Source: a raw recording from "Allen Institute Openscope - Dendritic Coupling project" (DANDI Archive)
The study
Awake, head-fixed mice, free to run on a wheel, watch Gabor-patch sequences and natural movies, first regular and in later sessions with pattern violations, while two depths of a visual cortical area are imaged together. The collection was made to ask whether coupling between apical dendrites and cell bodies depends on how well visual input matches predictions.

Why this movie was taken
A session without violations. Male mouse 631188 (Rbp4-Cre;Camk2a-tTA;Ai93, 144 days), posteromedial visual area. Two-photon GCaMP6f in layer 5 pyramidal neurons; brighter means higher calcium. Left panel: nominal depth 20 µm, aimed at apical dendrites. Right: 300 µm, aimed at cell bodies. A bright cell can ghost at the same spot in the other panel. Blank screen 0 to 9.9 s, then Gabor sequences to 44.4 s (four 0.3 s images, 0.3 s blank, every 1.5 s). Running speed is 0 throughout. 160 frames over 44.41 s, each averaging 3 raw frames (10.7 Hz), so single images are barely resolved. Motion-corrected and denoised by the authors; fixed contrast set separately per panel, gamma 0.7. Scale not recorded; the picture may be rotated or mirrored.

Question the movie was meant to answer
How does calcium activity in each plane behave during blank screen and regular Gabor sequences, and is activity in the two planes related?

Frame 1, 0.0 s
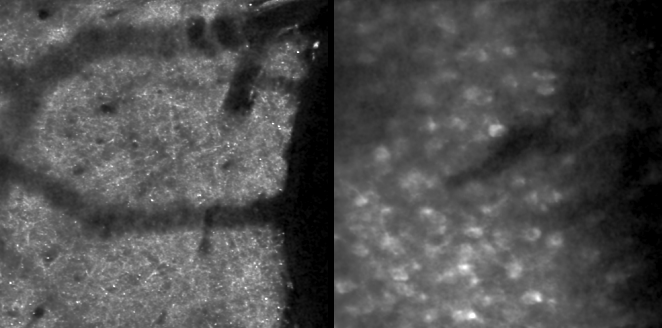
Layer 5 pyramidal neurons span most of the cortical depth, so one cell can be sampled far from its soma. Their apical tufts branch in layer 1, where long-range feedback and modulatory axons arrive, while the soma and basal dendrites integrate mostly local and feedforward input. From other work, somatic spikes can back-propagate into the tuft, and strong tuft input can trigger dendritic calcium spikes that promote bursting. GCaMP6f reports calcium entering with both, but a single image cannot tell them apart. The experiment will ask whether predictable Gabor sequences engage the two compartments together.

In the shallow plane, fine processes and bright puncta form a dense mesh, consistent with many intermingled tufts, interrupted by unlabelled blood vessels. In the deep plane, somata appear as rounded bodies, several with dim centres because GCaMP is largely excluded from the nucleus. The deep tissue fades on the side beneath the broad dark band in the shallow plane, probably because an overlying vessel absorbs light, so dimness there need not mean silence.

The mouse is stationary before a blank screen. One soma beside the deep vessel stands out, perhaps from recent spiking or high resting indicator; only later frames can separate these.

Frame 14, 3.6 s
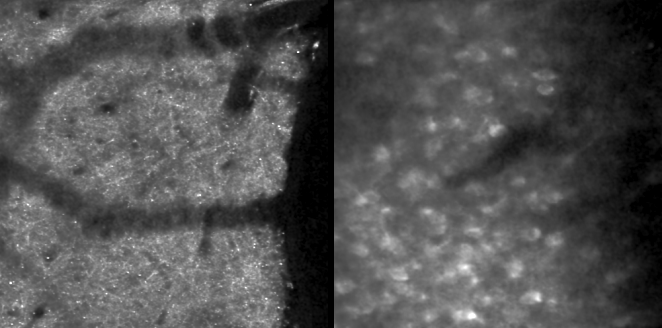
The layer 5 population stays mostly quiet under the blank screen, with no synchronous wave of calcium in either plane. The clearest change is in the soma beside the deep vessel, which brightens slightly by 0.8 s, loses about a tenth of its signal by 2.0 s and then holds level to 3.6 s, while most neighbours hold their brightness. A fall over about a second is what GCaMP6f would show after a few spikes, so fixed indicator level alone does not explain why it stood out at first, but it stays the brightest cell around, so high resting indicator may still contribute.

Focus is a serious alternative for so small a change: the fine pattern of both planes drifts slowly over these seconds, the paired somata nearer the shaded tissue now show crisper rims around dim nuclei, and the cell's own outline changes, as a small axial brain shift would produce despite lateral motion correction.

The tuft mesh keeps its pattern, apart from slightly brighter processes beside a shallow vessel, which the same shift could explain. Nothing here links them to the dimming soma, though an isolated tuft signal could be lost among so many intermingled branches.

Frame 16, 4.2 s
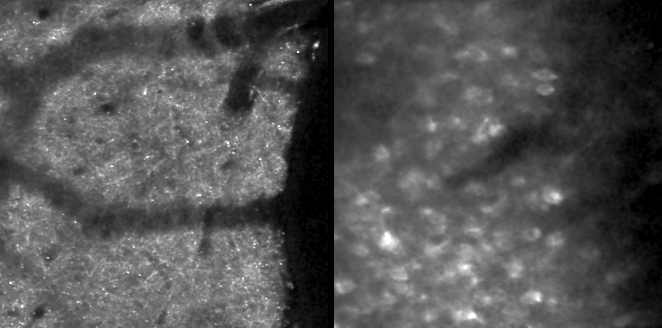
Several layer 5 neurons probably fire brief bursts during the blank screen, showing that this population can be active without patterned visual input. Two well-separated somata brighten sharply between 3.9 and 4.2 s: one among the dense cells, the other bordering the shaded tissue. Nearby cell outlines hold steady, so a focus shift explains this poorly, and the fast rise fits calcium entering with a few clustered spikes. Their joint onset could reflect shared recurrent or modulatory input, but two cells within 0.3 s could also be chance.

Beside the deep vessel, a wedge-shaped neighbour with a dim centre, probably a pyramidal soma, brightens within the same 0.3 s while the soma it touches barely changes. Such a difference between touching cells favours separate cellular activity over a common focus change.

In the tuft plane, a scatter of puncta across the central mesh, several of them in a row, brightens clearly and in step with the somata. This could be calcium entering thin branches of the active cells, or shared input to many tufts, but puncta this sparse cannot be assigned to particular somata.

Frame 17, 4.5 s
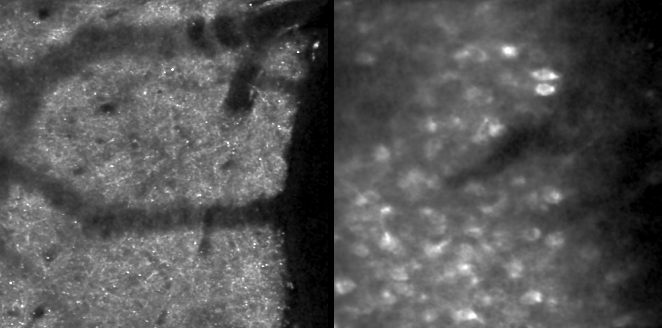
Activity spreads into the most coordinated moment so far, still without patterned input: about a dozen deep-plane regions are active at once. Both paired somata near the shaded tissue and a compact third soma close by brighten strongly within 0.3 s, and several somata among the dense cells brighten with them, while neighbouring outlines stay put. Calcium entering during bursts of spikes is the best explanation, and the dim nucleus now ringed by bright cytoplasm in the lower paired cell fits a somatic signal. That makes focus a poor explanation for this rise, even if it sharpened the pair's rims earlier.

The two somata that rose by 4.2 s have already lost about half of their rise, as GCaMP6f would after a few spikes, which supports brief bursts. Near-simultaneous onset in so many cells suggests shared recurrent or modulatory drive more than chance, though one event cannot prove it or show that the earlier cells recruited them.

In the tuft plane the puncta that brightened at 4.2 s are fading and no new rise matches the bright pair, so any back-propagating signal from them is either too weak there or in branches outside the plane.

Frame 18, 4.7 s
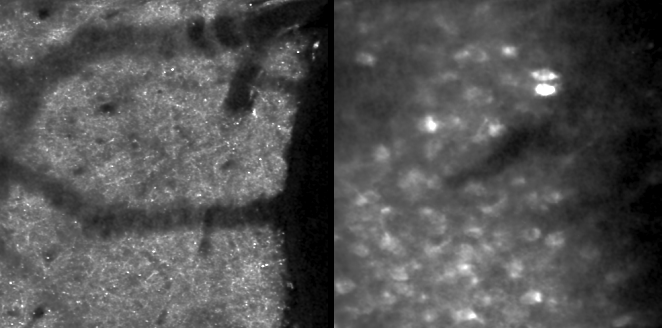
The burst has become cell-specific: the lower paired soma keeps gaining calcium, now beyond the display range, so its dim nucleus can no longer be judged. It is probably still spiking, or fired a second burst. Its partner stays bright with little further rise, while the compact third soma is already fading. A common input may have started all three, but their separate courses suggest that each cell's own excitability and inputs set how long it fires, and they weaken my case for one shared drive.

A soma farther from the pair, on the dense-cell side, also brightens sharply while its neighbours do not, continuing the scattered activity under the blank screen.

In the tuft plane, a small process at the end of the short vessel brightens. It does not overlie the bright pair, which argues against a direct ghost. Local dendritic calcium entry or back-propagating spikes could explain it, but matched timing in one event cannot assign it to either cell.

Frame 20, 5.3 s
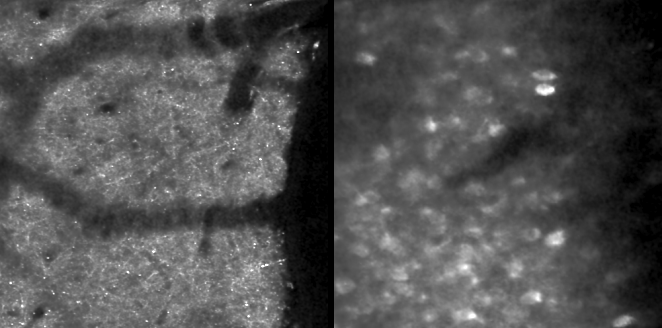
The paired layer 5 neurons are coming out of their bursts, with calcium probably being pumped and buffered away faster than new spikes admit it. The upper soma declines steadily after 4.7 s, while the lower one stays beyond the display range through 5.0 s and eases only by 5.3 s. Clipping hides its true peak, but the staggered endings fit cells that stop firing separately. The soma on the dense-cell side fades too.

Activity meanwhile moves to scattered cells elsewhere: a soma at the far lower margin and one in the opposite upper corner are brighter by 5.0 s, then one bordering the shaded tissue, well away from the deep vessel, rises sharply by 5.3 s. Such spread-out onsets resemble a loose run of bursts more than a wave crossing the tissue.

The tuft process beside the short vessel has nearly faded, so it was a brief calcium event. Thin dendrites generally clear calcium faster than somata, so its earlier decline is compatible with either back-propagation or local input. The newly active somata have no clear tuft counterpart.

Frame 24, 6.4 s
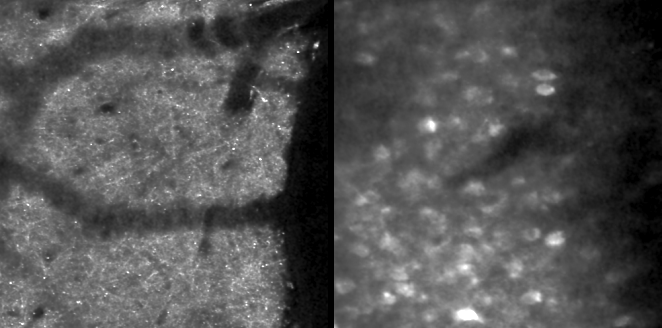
Layer 5 bursts continue without patterned input, and the tuft plane now gives its clearest calcium event so far. By 5.9 s a soma among the dense lower cells brightens abruptly and one near the shaded tissue intensifies. Both stay high at 6.1 s and are fading by 6.4 s, the first having lost about half of its rise. A different set then rises between 6.1 and 6.4 s: a soma at the lower margin, another on the dense-cell side and, more weakly, one just below the deep vessel.

The process beside the short shallow vessel brightens along a branched length by 5.9 s, peaks at 6.1 s, then fades. A longer branched process near the upper edge of the tuft plane does the same even more strongly, and short segments beyond the lower shallow vessel light up at 5.9 s. Their connected, thin shapes favour dendritic calcium over a somatic ghost. The paired somata fade throughout, weakening any link between them and these processes. The abrupt dense soma follows almost the same time course as the branches, so back-propagation into its tuft is plausible, but cells outside the deep plane or a tuft-wide dendritic spike could produce the same match. The 6.4 s somatic rises have no clear tuft partner.

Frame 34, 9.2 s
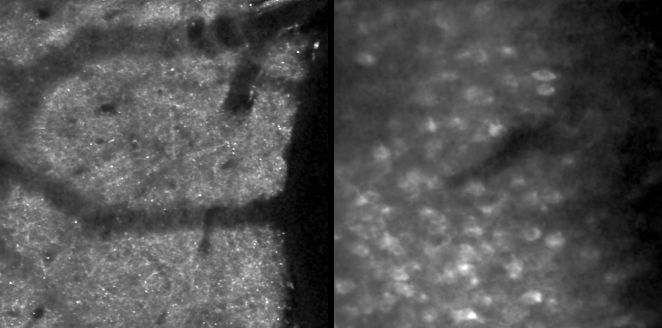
The layer 5 population settles into a quieter stretch before the Gabor sequences begin, with calcium clearing from earlier bursts faster than new spikes replace it. The dense-cell-side soma that was bright at 6.4 s loses most of its signal by 7.0 s, as expected after a short burst. The lower-margin soma and the lower paired soma decline over seconds, and the latter ends dimmer than its partner. That is slow for GCaMP6f, so these cells probably kept firing at a low rate or had a large calcium load to clear.

Two clear new events interrupt the decline. The soma just below the deep vessel, which had begun a weaker rise at 6.4 s, is bright at 7.8 s and back near its earlier level by 8.4 s. Then the soma in the upper corner that was active at 5.0 s brightens again at 8.9 s and has nearly recovered by 9.2 s. Neighbours hold steady in both cases, suggesting brief, cell-specific bursts that single neurons can repeat within seconds.

In the tuft plane, the process beside the short vessel fades and nothing clearly matches either burst. The two planes become quieter together, but this is too loose to show coupling.

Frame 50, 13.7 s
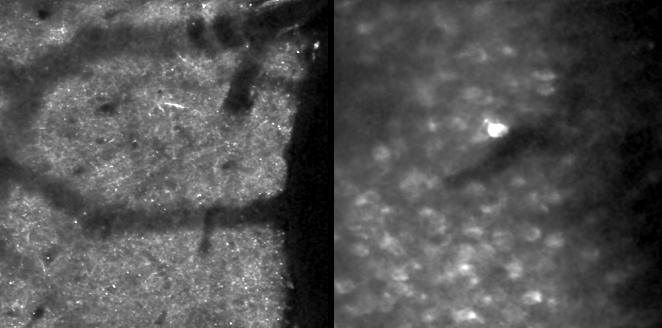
Gabor sequences start at 9.9 s, yet layer 5 continues with sparse single-cell bursts rather than a population-wide rise. The upper paired soma brightens at 9.5 s and more at 9.8 s, before the first Gabor image, dips at 10.1 s, then saturates by 10.6 s while its partner barely changes. A bout that starts under the blank screen cannot be an onset response, although the first images could have prolonged it. The dense-cell-side soma rises at 10.3 s and the soma just below the deep vessel peaks at 10.9 s, both after onset, but both also burst under the blank screen and neither repeats in this interval. Calcium is back near rest in these two by 11.5 s and falling in the upper paired soma.

A soma beside the deep vessel then brightens slightly from 12.3 s and saturates by 13.7 s, probably through a larger or repeated burst. In the central tuft mesh, an elongated process becomes bright within the same 0.3 s, with weaker segments nearby. Its shape and offset from that soma argue against a ghost. Back-propagation into one cell's tuft or a dendritic spike helping drive its burst would fit, but a single coincidence cannot establish shared identity, and other short processes brighten too.

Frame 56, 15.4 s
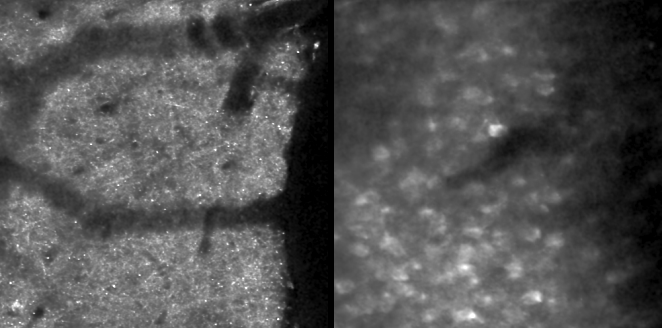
The burst beside the deep vessel ends and this layer 5 neuron clears its calcium. The soma stays beyond the display range through 14.0 s, falls by 14.2 to 14.5 s, then fades slowly through 15.4 s. The wedge-shaped flank touching it brightens too, peaks at 14.0 s and is mostly down by 14.2 s. It encloses a dim centre and brightened alone at 4.2 s, so it is probably a neighbouring pyramidal soma firing its own short burst, with some scattered light added. A blurred, probably out-of-focus soma nearby and one in the upper corner flash at 14.0 s.

The elongated tuft process stays bright at 14.0 s and has nearly gone by 14.2 s, ahead of the soma. Their overlapping peaks modestly strengthen the case for a link, and thin branches should clear calcium sooner, but the flank cell's timing fits as well. Other tuft processes, including one beside the short vessel, also peak at 14.0 s, so several cells shared this moment and common input remains possible.

The sequence due at 14.4 s evokes no population-wide rise. By 15.4 s a small tuft cluster in the far lower corner lights up without a clear somatic partner, consistent with local input or an unsampled cell.

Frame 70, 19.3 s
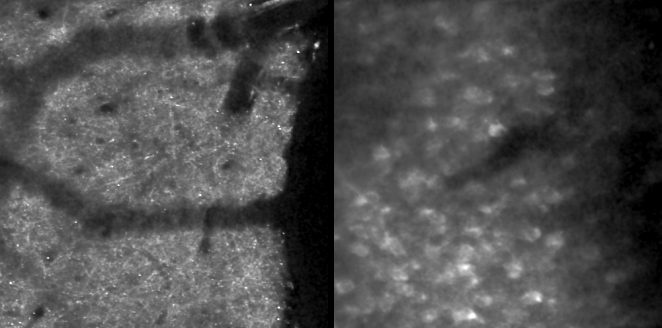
Layer 5 stays sparsely active as the Gabor sequences repeat: three neurons fire what are probably brief, separate bursts. A compact soma near the paired cells is already brighter at 15.6 s, peaks at 15.9 s and is near its earlier level by 16.5 s. A dense-cell soma then brightens abruptly at 16.5 s, and another, not far from the dense-cell end of the deep vessel, peaks at 16.8 s as the first declines. Both have faded by 17.3 s while their neighbours hold steady. The first burst starts before the sequence due at 15.9 s, so that sequence cannot have driven it. The other two fall within the sequence, but the sequences due at 17.4 and 18.9 s bring no clear repeat, so no cell here looks reliably stimulus-locked.

The soma beside the deep vessel dims only slightly and remains the brightest in its neighbourhood, suggesting residual firing or high resting indicator.

The lower-corner tuft cluster is still bright at 15.9 s and sinks slowly to rest by about 18.5 s, much more slowly than any of these somatic bursts and matching none of them. The rest of the tuft mesh is quiet through 19.3 s. Continued local input or an unsampled cell could explain the mismatch without decoupling.

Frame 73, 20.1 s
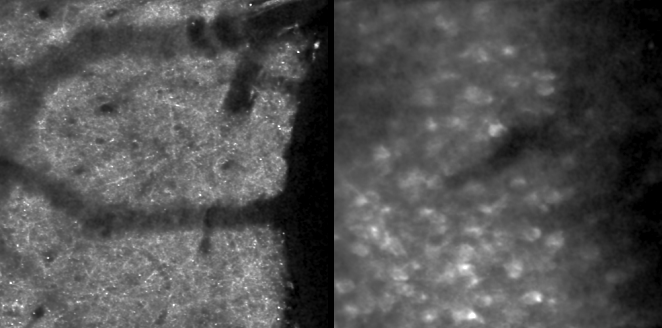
A single layer 5 neuron probably fires a brief burst near the end of this Gabor sequence, while the cells around it stay near their earlier calcium levels. A compact spot in the dense cluster, on the side away from the shaded tissue, brightens sharply between 19.8 and 20.1 s. Neighbouring outlines hold steady, which argues against a focus shift. The spot is smaller than most somata nearby, so it could be the edge of a cell body or a proximal dendrite rather than a whole soma in focus.

The rise falls around the fourth image of the sequence that began at 18.9 s. A response to that image is possible, but similar isolated bursts occurred under the blank screen, and only repeats could separate selectivity from chance.

In the tuft plane, one short process at the edge of the central mesh brightens within the same 0.3 s while the rest stays quiet. It lies well away from the spot's position, so it is not a ghost. Back-propagating spikes or a dendritic event in one cell's tuft would produce such a match, but one coincidence cannot show that they share a cell.

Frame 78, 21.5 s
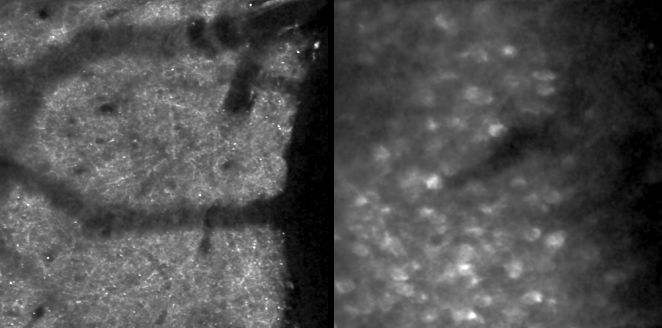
Two layer 5 neurons probably fire brief bursts in turn during this Gabor sequence. The compact soma near the paired cells, probably the one bright at 15.9 s, is near rest at 20.4 s, bright at 20.7 and 20.9 s, and nearly back to rest by 21.5 s. As its calcium clears, a soma at the dense-cell end of the deep vessel starts to rise by 21.2 s and is brighter still at 21.5 s, with a weaker rise in one bordering the shaded tissue. Neighbouring outlines hold steady, arguing against a focus shift.

The first rise follows the 20.4 s onset within 0.3 s, and the second overlaps the third and fourth images, so both could be visual responses. But the compact cell began its previous burst before a sequence and fired under the blank screen too, so its bursts do not keep one phase of the sequence. Spontaneous firing remains as likely.

The first burst has no clear tuft partner. With the second, thin processes beyond the shallow vessel, one of them branched, brighten weakly at 21.2 and 21.5 s. Their joint onset would fit back-propagation into one cell's tuft, though two active somata and several branches leave the pairing open.

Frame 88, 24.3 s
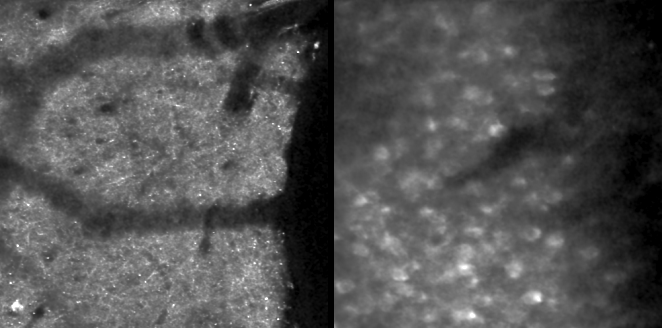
A tuft cluster in the far lower corner, probably one branch or a few neighbouring branches, has a calcium event at 22.9 s, returns to rest by 23.5 s, and lights up more strongly at 24.3 s. It appears to be the cluster that lit up at 15.4 s. All three events fall around the fourth image of their sequences (onsets at 14.4, 21.9 and 23.4 s), so visual drive is worth considering. Other sequences brought no visible repeat, so a selective but unreliable response and chance both remain possible.

The soma plane is quieter. The burst at the end of the deep vessel is over by 22.1 s, as expected when spiking stops and calcium clears within about half a second, and the soma bordering the shaded tissue that rose with it has settled equally fast. A lower dense-cell soma brightens modestly at 22.9 s, alongside the first tuft event, but has no comparable rise with the stronger second one. This argues against a simple link; local tuft input or an unsampled cell fits better.

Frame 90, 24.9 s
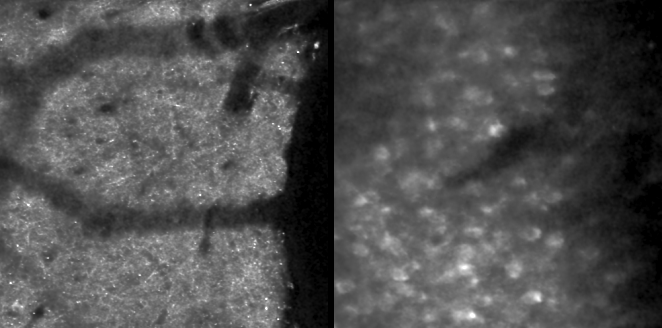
The active layer 5 compartments clear their calcium during the blank between Gabor sequences, with little new firing to replace it. The lower-corner tuft cluster is still bright at 24.6 s, though weaker, and has nearly returned to rest by 24.9 s. Pumping and buffering after a brief dendritic event would explain this.

A small soma at the shaded edge has already lost much of its signal by 24.6 s and is faint by 24.9 s, while larger somata nearby dim only slightly. It probably stopped firing after a short burst. This soma clears ahead of the tuft cluster, the reverse of what simple back-propagation into thin branches would predict, so they probably belong to different cells or had separate drive.

The rest of the tuft mesh stays quiet through the end of the blank, so the corner event did not spread to other branches in this plane. The next sequence is only just due at 24.9 s, leaving no time for a response to it.

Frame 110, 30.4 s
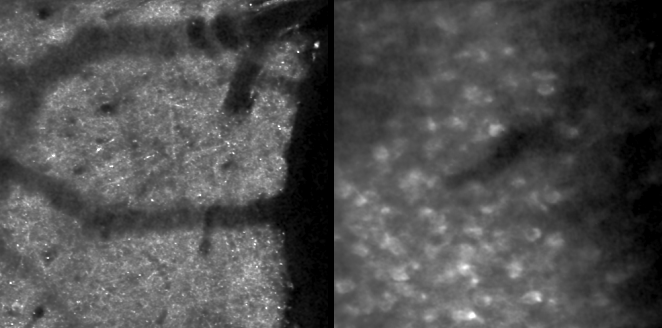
Layer 5 stays mostly quiet through three regular Gabor sequences and into a fourth, with one brief shared event. At 27.1 s, around the third image, the lower-corner tuft cluster has its strongest event so far while several scattered deep-plane somata brighten together, one in the dense cluster most clearly. All are fading by 27.4 s and nearly back to rest by 27.7 s. The somata were not active with the 24.3 s cluster event, so they are probably not its cell bodies, and shared input to several neurons fits better. The event's place in the sequence also differs from the earlier ones, which weakens image locking. The soma beside the deep vessel barely changes, so high resting indicator or steady firing now explains its lasting brightness better than residual calcium from its 13.7 s burst.

At 29.6 s, about 0.2 s into the sequence, scattered puncta brighten on opposite sides of the central mesh without a clear somatic partner. Most have faded by 30.4 s, when short processes near them light up, probably through local dendritic calcium entry or back-propagation from an unsampled cell. In that frame a soma just past the shaded end of the deep vessel brightens too. The earlier puncta give little evidence of coupling, but the 30.4 s processes and soma share one time step.

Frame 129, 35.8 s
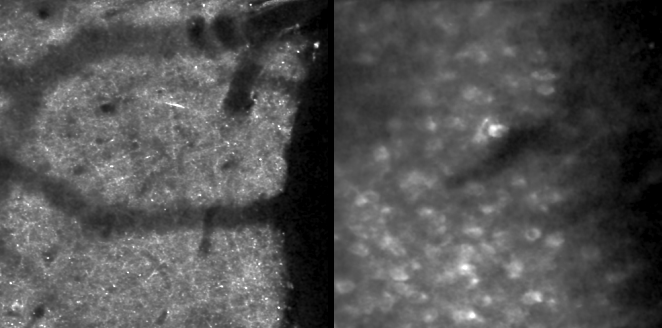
A layer 5 soma beside the deep vessel probably fires a strong burst at the end of this interval, together with a tuft branch. The soma stays near its lasting baseline until 35.2 s, edges up at 35.5 s and is much brighter at 35.8 s, as is the wedge-shaped neighbouring soma touching it. In the tuft plane, a thin straight process, only faint at 34.1 s, is now bright, its shape and offset arguing against a ghost. It overlaps the elongated process of the 13.7 s burst, so the same branch has now twice been active with this pair of cells. That strengthens the case for one neuron, but not whether soma or tuft led, and the neighbour could equally own the branch. The bursts fall at different points of their sequences, so neither looks locked to one image.

Elsewhere the planes mostly act apart. The lower-corner tuft cluster has strong events at 31.0 s, starting before its sequence, and at 33.5 s, with nearby processes lighting up at 33.0 s, so it keeps no fixed phase. A dense-cell soma bursts at 33.5 s beside the second event but not the first. The compact spot seen at 20.1 s brightens again at 32.7 s, this time without its tuft process, and a dense-cell-side soma flashes at 34.9 s without a clear partner.

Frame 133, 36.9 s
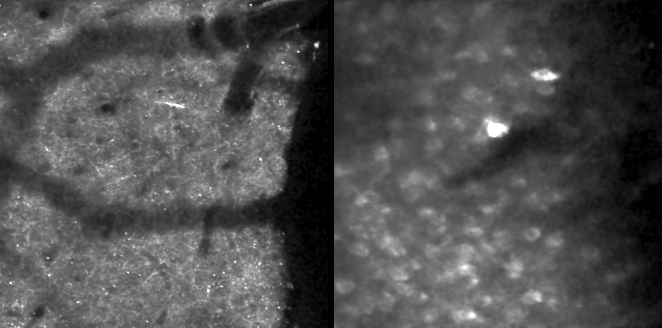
The soma beside the deep vessel and the thin tuft process now look like parts of one layer 5 neuron, because their calcium falls and rises together twice. Both are down at 36.3 s, then brighten again by 36.6 s and stay bright at 36.9 s, with the soma beyond the display range. This probably reflects a second, stronger burst, with back-propagating spikes or a dendritic calcium spike engaging the tuft; about 0.3 s between views cannot show which led.

The touching wedge-shaped neighbour shared the first burst but rises little in the second, while the soma and process reach their highest levels. That favours the soma beside the vessel as the branch's source without excluding its neighbour.

The upper paired soma joins only this second burst, rising by 36.6 s and further by 36.9 s while its partner stays flat. Because the process was already bright at 35.8 s without it, that cell is an unlikely source, though it may share drive, and a tuft cluster beyond the shallow vessel brightens with it by 36.9 s. Their rise begins around the fourth image and continues through the blank, but the first burst peaked earlier, so image locking remains unproven.

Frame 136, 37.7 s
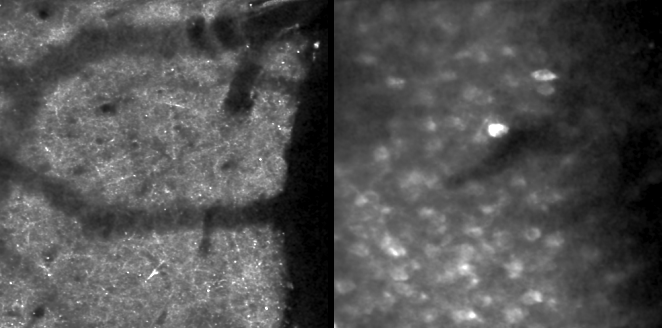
The second burst in the putative soma-tuft pair is ending: the thin tuft process loses most of its calcium by 37.4 s and has nearly vanished by 37.7 s, while the soma beside the deep vessel still exceeds the display range. Faster clearance from a thin branch would explain this lag, as after the 13.7 s burst, but clipping could hide a somatic decline or continued firing. The upper paired soma dips at 37.1 s, brightens again at 37.4 s and only then fades, so it probably fired a further short burst that this process did not share.

Activity now shifts to other compartments. A branched tuft process across the shallow vessel, faint until 37.1 s, is bright by 37.4 s, during the second Gabor image, and brighter at 37.7 s. Its forked shape suggests calcium entering connected dendritic segments. In the deep plane, a body cut off by the lower corner of the field follows the same course, faint at 37.4 s and bright at 37.7 s, so it is a candidate source. Two distant somata brighten by 37.7 s: one in the dense cluster, and a smaller one already rising at 37.4 s. The dense-cluster soma lags the tuft, so back-propagation from its visible burst is unlikely.

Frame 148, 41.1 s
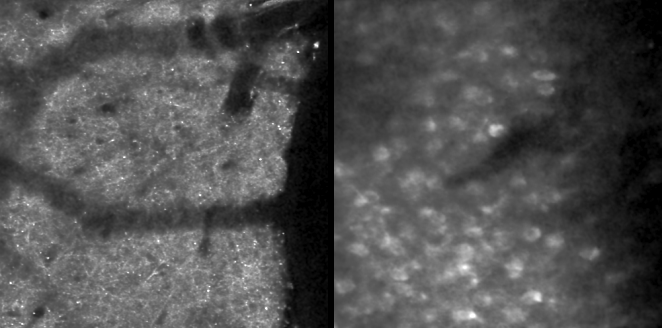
The soma beside the deep vessel is finishing its large burst: its calcium falls from 37.7 s toward its lasting baseline by 41.1 s, with no new rise in its putative tuft branch. More than three seconds is slow for GCaMP6f, so a large calcium load or tapering spikes probably prolong the fall. The upper paired soma also fades close to its partner's level, while the dense-cluster soma peaks at 38.0 s and loses most of its signal by 38.8 s.

The forked tuft process beyond the shallow vessel dims by 38.0 s, then begins to brighten at 39.4 s and peaks at 39.7 s, before the sequence due at 39.9 s. Its first event came during a second image, so it keeps no fixed phase. The dense-cluster soma stays quiet this time, but the body cut off by the lower corner of the deep plane again brightens with the fork, strengthening it as a candidate source.

A dense-cell soma rises at 38.8 s and peaks at 39.1 s, and a vertical tuft process follows the same course at an offset position, which argues against a ghost; one coincidence cannot establish a shared cell. Another soma at the dense-side margin flashes at 38.8 s. By 41.1 s a soma near the shaded tissue has brightened, continuing the sparse, scattered firing.

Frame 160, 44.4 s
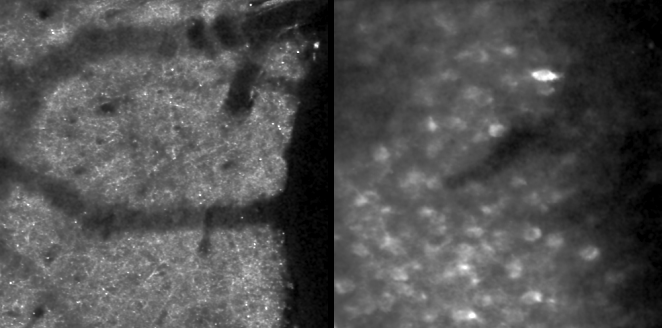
Much of one layer 5 tuft probably fires a dendritic calcium event peaking during the third Gabor image. The forked process beyond the shallow vessel begins to rise at 41.9 s, and at 42.2 s it lights up together with thin segments on both sides, all nearly back to rest by 42.7 s. The deep-plane body cut off by the lower corner rises at 41.9 s, peaks at 42.2 s and fades more slowly. It has now brightened with the fork three times out of three, so it is the likeliest cell body. Widespread, brief synchrony with a soma fits back-propagating spikes or a tuft-wide calcium spike; in mouse V1, layer 5 tuft transients are mostly widespread and coupled to the soma [PMC6974354]. Branches of several cells could still be involved.

A short tuft process in the central mesh flashes at 44.1 s and is fading when the upper paired soma exceeds the display range at 44.4 s, with its partner flat. The soma near the shaded tissue brightens again from 44.1 s. One such event cannot pair either cell with the process. The paired cell's rise comes at the end of the blank, later in the sequence than its 36.6 s rise, and it also burst before any Gabor image at 9.5 s. Across this recording, activity stays sparse and not reliably stimulus-locked.

